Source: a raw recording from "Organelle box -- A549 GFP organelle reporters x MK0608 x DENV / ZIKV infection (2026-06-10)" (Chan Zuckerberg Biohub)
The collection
Live A549 human lung adenocarcinoma cells, each well carrying one GFP organelle marker and one mCherry virus reporter, are filmed with or without dengue or Zika virus, and with MK-0608 (described as a chemical inhibitor of viral genome replication) or its solvent DMSO. With this marker there are uninfected and dengue-infected wells, each with DMSO or drug.

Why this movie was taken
It is one of 16 fields of the dengue plus 30 uM MK-0608 condition; nobody chose it for what it shows, and fields of a well may overlap. Top left: GFP-TOMM20 (mitochondrial outer membrane), maximum projection that may not span the whole cell depth. Top right: label-free phase, one plane. Bottom left: mCherry pAL40, a dengue infection sensor; from general knowledge, not the record, such sensors are anchored in the endoplasmic reticulum and enter the nucleus once cut by the viral protease. Bottom right: merge, GFP green, mCherry magenta. Spinning-disk confocal, 0.352 µm per pixel, gamma 0.7, fixed contrast; bright parts can saturate. Four frames, at 0, 6, 12 and 18 h after the first; filming began a few hours after virus addition (exact delay and dose not given). Cells can move, divide or detach unseen between frames. No bleaching, drift or focus correction was added.

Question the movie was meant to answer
In dengue-exposed cells given MK-0608, what happens over 18 h to the sensor's distribution, the mitochondria and the cells, if anything?

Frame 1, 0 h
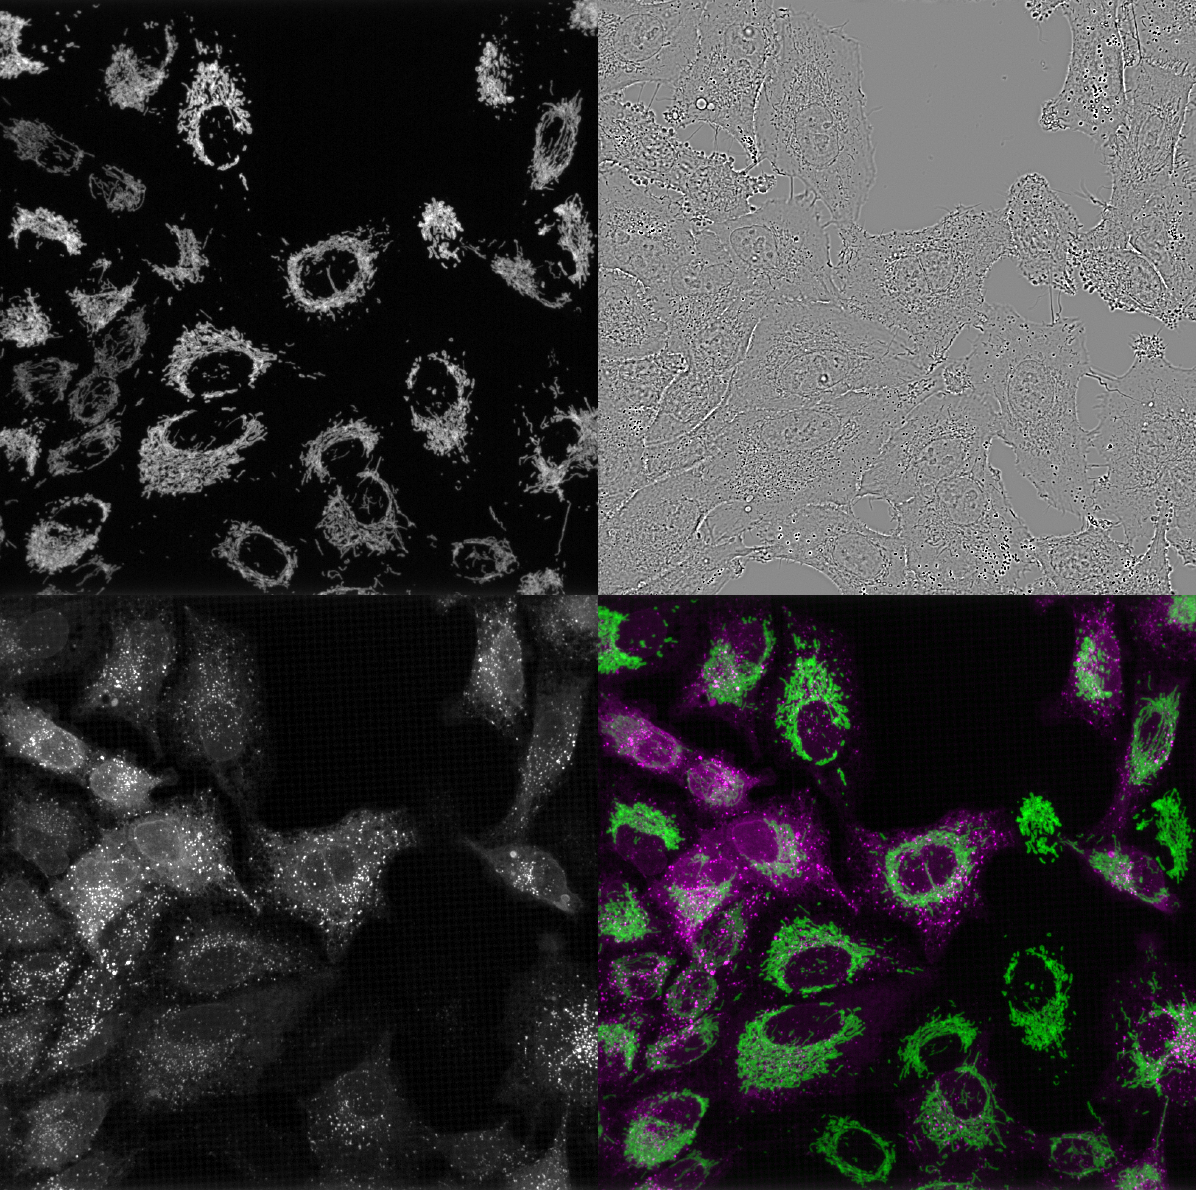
These A549 lung epithelial cells carry two reporters: GFP-TOMM20 on the mitochondrial outer membrane and the dengue sensor pAL40. Dengue enters by endocytosis, and its RNA is translated at the ER into a polyprotein that the viral NS2B-3 protease helps cut. If pAL40 works like similar sensors, that protease frees mCherry from the ER to enter the nucleus. MK-0608, known from other work as a nucleoside analogue that blocks the viral polymerase, should not stop translation of incoming genomes, but should prevent the amplification that yields abundant protease. The test is whether the sensor stays out of nuclei and the cells stay healthy.

A few hours after virus addition, the sensor shows no clear sign of widespread cleavage. It fills the cytoplasm as haze and puncta, and most nuclei are no brighter than their surroundings. One strongly expressing cell left of centre has appreciable nuclear-region signal, so it is worth following, though out-of-focus ER could contribute. The puncta are probably mCherry in lysosomes or aggregates. Expression varies widely, and cells with almost no sensor cannot report infection.

Mitochondria form dense perinuclear networks of tubules and short rods, more compact in a few cells. Phase shows mostly flat, spread cells in an incomplete monolayer, some rich in granules, without widespread rounding.

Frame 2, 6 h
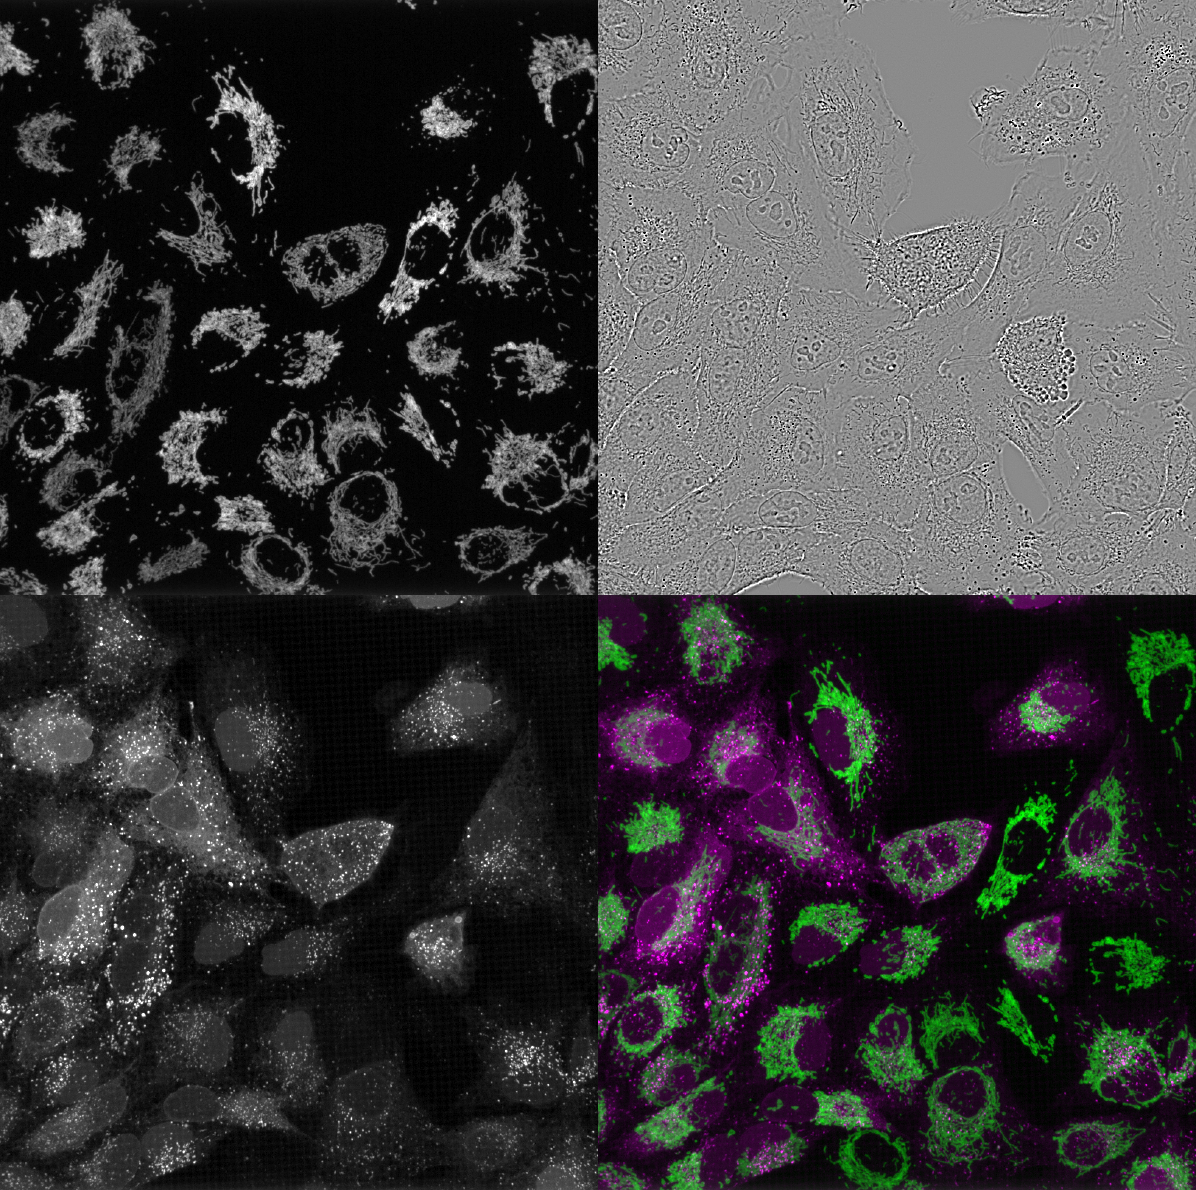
The sensor has begun to enter nuclei in a minority of cells, which suggests that some viral protease is active despite MK-0608. Smooth, filled nuclei now stand out in cells bordering the gap, in several on the left and in a neighbouring pair near the centre. About six contrast strongly with their cytoplasm, where one did at 0 h. Fields of the uninfected wells, with or without drug, show no such gain, so leakage or the drug alone is an unlikely cause. In fields of the dengue well without drug about 25 nuclei are already this clear, so MK-0608 probably slows the virus without stopping it. Either incoming genomes yield a little protease, or polymerase block is incomplete. Phase shows nucleoli more sharply, so a focus shift may exaggerate the contrast.

The response is uneven: the central cell, with mitochondria around two nuclear spaces, keeps its sensor mostly cytoplasmic.

That cell has pulled in and become granular, leaving retraction fibres. It had two interphase nuclei at 0 h and still does, so division is an unlikely reason; stress or ordinary retraction is likelier. Another nearby is compact and blebbed, without a filled nucleus, and may be dying. Most cells stay flat, and several have spread into the gaps. Their mitochondria remain tubular, often as crescents beside the nucleus, without general fragmentation.

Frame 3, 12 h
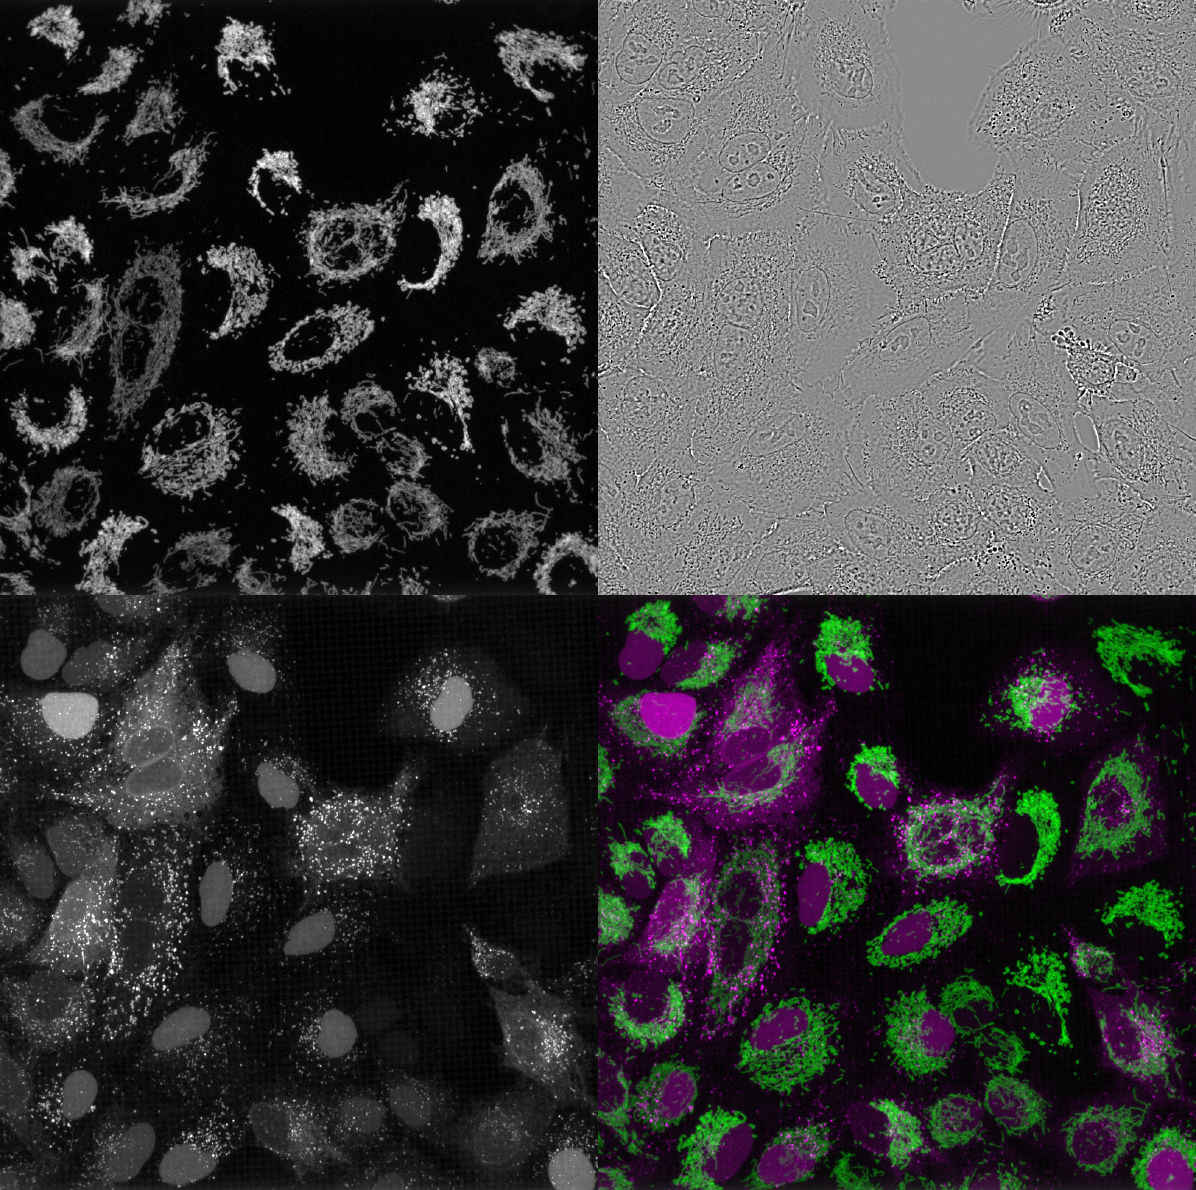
Sensor cleavage has advanced, so viral protease is probably still acting despite MK-0608. In many cells mCherry now fills smooth, oval nuclei while the cytoplasmic haze has faded to scattered puncta; about 15 nuclei stand out strongly, against six at 6 h. One cell beside the gap shows the scale: its nuclear signal has roughly doubled since 6 h. Focus alone would not explain that reversal, and fields of uninfected wells, with or without drug, still show almost none. Dengue fields without drug have 34 to 45 such nuclei by now, so this well lags them. Incomplete polymerase block and slow accumulation of product cut by protease from incoming genomes both fit a delay.

The split between cells is sharper. The central cell, the elongated binucleate cell, a strongly expressing pair at upper left and two cells on the right keep a mainly cytoplasmic sensor. They may be uninfected, or hold too little protease to detect.

Several cells with nuclear sensor have short, rounded or ring-like mitochondria, while many sensor-cytoplasmic cells keep thin tubules. Dengue protease cuts mitofusins in A549 cells (PMC4696832), but short forms were already present in some cells at 0 h and also occur in uninfected wells. They are most obvious in cells rich in TOMM20, so marker level or ordinary variation could explain the split.

The central cell has re-spread with its two nuclei, so its contraction was reversible. The blebbed cell has instead shrunk further, its sensor still not nuclear. Most cells remain attached and flat.

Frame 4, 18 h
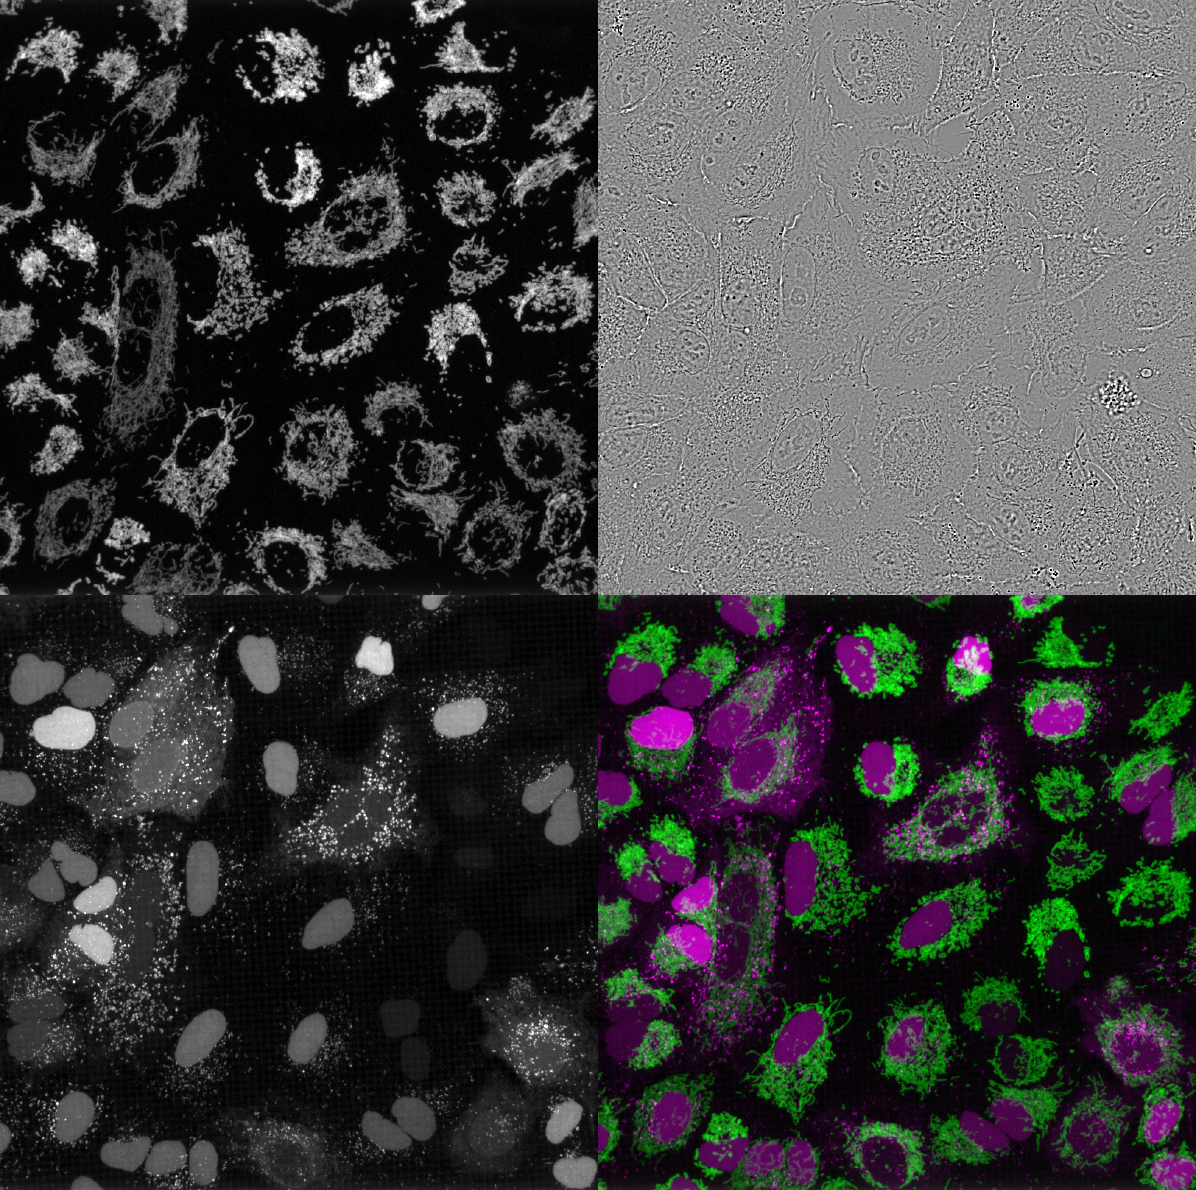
Sensor cleavage has reached cells that lagged at 12 h, while most cells stay attached and flat. About 29 nuclei now stand out strongly, roughly twice the number at 12 h. The strongly expressing upper-left pair now has nuclei about one and a half times as bright as the surrounding cytoplasm, against near equality before. Two intensely labelled nuclei lie beside the elongated binucleate cell, where a neighbour's sensor was mostly cytoplasmic, and a matched pair has replaced a large sensor-cytoplasmic cell at the right. Each pair could be daughters of a division between frames, or cells that moved in. More faint nuclei appear in weak expressers. Fields of uninfected wells remain almost without filled nuclei at 18 h, with or without MK-0608, so the conversion depends on virus exposure. Dengue fields without drug had reached or passed this count by 12 h: the drug seems to delay conversion, not prevent it. Residual replication or slow product accumulation could both do this.

The central binucleate cell shows no nuclear build-up, and the elongated one has gained at most a faint nuclear signal, so conversion is not simply a matter of time.

Mitochondria follow the split only loosely: some converted cells have short rods, but the upper-left pair keeps thin tubules and another converted cell has long loops. That argues against a direct link between protease and fragmentation.

Spreading cells have nearly closed the upper gap. The blebbed cell at lower right is probably dead, leaving a granular clump with little TOMM20; it showed no nuclear sensor before this, so its death did not visibly follow conversion.

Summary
Dengue RNA is translated at the ER into a polyprotein that the viral NS2B-3 protease helps cut. If pAL40 works like similar sensors (PMC9640912), that protease also releases mCherry into the nucleus. MK-0608 should block genome copying but not translation of incoming genomes.

At 0 h the sensor was mainly cytoplasmic haze and puncta. By 6 h mCherry filled a minority of nuclei, modestly brighter than the cytoplasm. By 12 h many cells had bright, smooth nuclei and had lost most of their haze. By 18 h most sensor-expressing cells had converted, including some that lagged at 12 h, while a few showed little or no nuclear mCherry. Strongly contrasting nuclei numbered about 1, 6, 15 and 29.

Mitochondria stayed perinuclear. Some converted cells had short rods or rings, but others kept tubules or long loops, and short forms also occurred at 0 h and in uninfected wells. Most cells stayed attached and flat, and they nearly closed the upper gap. The central cell contracted at 6 h and re-spread by 12 h. One blebbed cell shrank and probably died without visible conversion.

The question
With the control wells, the movie answers most of this. The sensor moves from cytoplasm to nuclei in most expressing cells despite MK-0608. Uninfected fields, with DMSO or drug, had at most three such nuclei at any time, so leakage, imaging time or drug alone does not explain it; virus exposure does. Two dengue fields with DMSO had about 25 at 6 h, 34 to 45 at 12 h and just over 40 at 18 h. This field and a second from the drug well had only 6 and 1 at 6 h, but 29 and 39 at 18 h. MK-0608 therefore probably delayed conversion by several hours without preventing it. That rests on one well per condition and two dengue fields of each kind, and cell numbers differ between fields. No drug-specific or infection-specific change in mitochondria was established, and there was little death.

It does not show why the block leaks. Reported half-maximal doses of this compound against flaviviruses are 5 to 15 µM (PMC4862633), so incomplete inhibition at 30 µM is plausible, but protease from incoming genomes could add up slowly to the same result. Cells with little sensor remain uninformative.

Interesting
1. Late and non-converting cells often lie side by side: the upper-left pair here converted late together, and patches of neighbours stay unconverted in another drug field and in a DMSO field. They may be clones that resist entry or replication, or share a local antiviral state. Two of the clearest here are binucleate, but a large binucleate cell in the other drug field converted in both nuclei, so two nuclei do not protect. Confidence is low to moderate. Test: map conversion against lineage, with viral RNA and interferon-response staining.

2. Several converted nuclei at 18 h lie in close pairs of similar brightness, including one at the right and one beside the elongated cell, each where a single cell stood at 12 h. They could be daughters of dividing cells, implying that sensor cleavage does not stop the cell cycle. Confidence is low to moderate, because no division was seen, it may have preceded cleavage, and some pairs may share one cell. Test: image every 10–15 minutes with a membrane or DNA marker.

3. Cytoplasmic haze fades as nuclei fill, but puncta persist in many converted cells. Uninfected cells carry similar puncta, so they are not made by infection. They may be a pool the protease cannot reach, such as mCherry in lysosomes. The persistence is clear; the explanation is a guess. Test: co-label LAMP1 and an ER marker, and compare with a cleavage-resistant sensor.

